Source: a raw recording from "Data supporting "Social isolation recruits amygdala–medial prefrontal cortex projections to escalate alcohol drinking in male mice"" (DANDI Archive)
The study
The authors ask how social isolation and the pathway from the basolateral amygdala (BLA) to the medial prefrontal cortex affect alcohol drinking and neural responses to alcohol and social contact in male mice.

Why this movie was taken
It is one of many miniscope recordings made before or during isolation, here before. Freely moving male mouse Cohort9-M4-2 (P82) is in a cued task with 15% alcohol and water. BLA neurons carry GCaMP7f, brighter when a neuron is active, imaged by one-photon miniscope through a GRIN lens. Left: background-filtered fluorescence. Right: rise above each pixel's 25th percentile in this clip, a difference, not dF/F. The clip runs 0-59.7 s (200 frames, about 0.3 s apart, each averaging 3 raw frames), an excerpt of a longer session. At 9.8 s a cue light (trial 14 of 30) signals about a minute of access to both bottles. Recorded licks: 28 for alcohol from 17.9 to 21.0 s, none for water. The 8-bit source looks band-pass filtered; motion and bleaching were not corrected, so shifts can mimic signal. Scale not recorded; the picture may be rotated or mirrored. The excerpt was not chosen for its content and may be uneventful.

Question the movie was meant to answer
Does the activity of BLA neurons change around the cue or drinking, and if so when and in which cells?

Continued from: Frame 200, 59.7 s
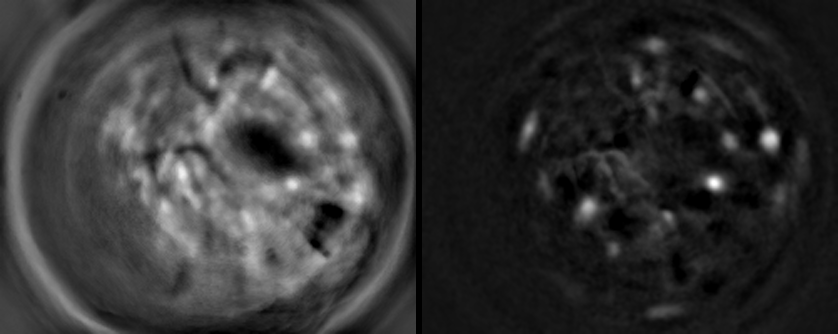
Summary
Principal neurons in the BLA generally fire sparsely under local inhibition. Calcium entering with spikes brightens GCaMP7f, then is cleared. Here, activity passed between small sets of cells for about a minute, with no population-wide burst. Before the cue (0–9.6 s), the looping-vessel cell was strong at 0.0 s and burst again to the same level at 5.4 s, while others rose and fell; the moderate neuron peaked at 9.3 s. After the light at 9.8 s, three cells began to rise by about 11.1 s. The looping-vessel cell peaked at 12.0 s and was well down by 16.8 s, before drinking; a small cell near the edge peaked at 12.3 s and another at 13.8 s. Around the alcohol licks (17.9–21.0 s), two cells near the field's edge strengthened: one, already active after the cue, from 18.0 to 19.5 s, the other from 18.9 s to a peak at 21.9 s. Without further licks, a pair below the looping vessel emerged by 28.2 s, and the elongated cell fired strongly at 30.3–33.6 s and again around 41–47 s. The edge-ward cell from the clip's start fired again at 34.8–37.2 s. Cells below the looping vessel were active at 46–52 s, and others across the dark central area at 54–59.7 s. Tissue shifts repeatedly mimicked or hid weak signals.

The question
The movie answers this only partly. Individual BLA neurons clearly change activity, but it cannot tie those changes to the cue or to drinking. The looping-vessel cell's post-cue rise is real, but it matches its levels at 0.0 and 5.4 s, so it may be one more spontaneous burst. The two smaller cells that rose with it were near their lowest level before the light and are at least as good cue candidates. Rises did not start clearly more often just after the light than at other times. In other work, BLA principal-cell activity follows reward and shifts to a learned cue (PMC7529459), so a response is plausible. The best drinking candidate is the edge cell that was silent until 18.6 s, a second after the first lick, and peaked at 21.9 s; it did not approach that level again. Its neighbour rose with the first licks but also after the cue and again at 22.5–22.8 s without licks. Cells also rose before the cue (5.4, 6.3–6.9, 9.3 s) and long after drinking (30.3, 41.7, 59.4 s). One trial, no water licks and uncorrected motion prevent a test of selectivity.

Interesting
1. The elongated cell fired in three episodes (about 24.6, 30.3 and 41 s), the last two lasting seconds. This could reflect intrinsic bursting or a repeated behaviour. I am confident of the activity and of its identity, because the source stays in the same place once displacement is allowed for. Cell tracking with synchronized behaviour video, plus slice recordings of identified BLA cells, could test this.

2. The elongated cell's close neighbour followed it by about a second twice (24–25.8 and 30.3–32.4 s) but not at 41 s, and had burst alone at 13.8 s. The delay argues against light spillover; a weak, delayed link or shared input is possible, and so is chance. Across the field, neighbouring cells were not more alike in time than distant ones, so local clusters are not supported, although the source's filtering could mask some similarity. Source separation, shuffled controls and two-photon imaging would help.

3. The looping-vessel cell is bright in the raw fluorescence at 0.0, 5.4 and 12.0 s, then sinks to its surroundings by about 28 s and stays low apart from a brief partial rise near 40 s. A rod-shaped, long-bright source near the vessel on the far side of the central dark area has dimmed by 59.7 s. Falling firing, perhaps by inhibition, is possible; confidence is moderate for the first cell and low for the second, where focus could have changed. Focus checks, repeated trials and interneuron silencing could test it.

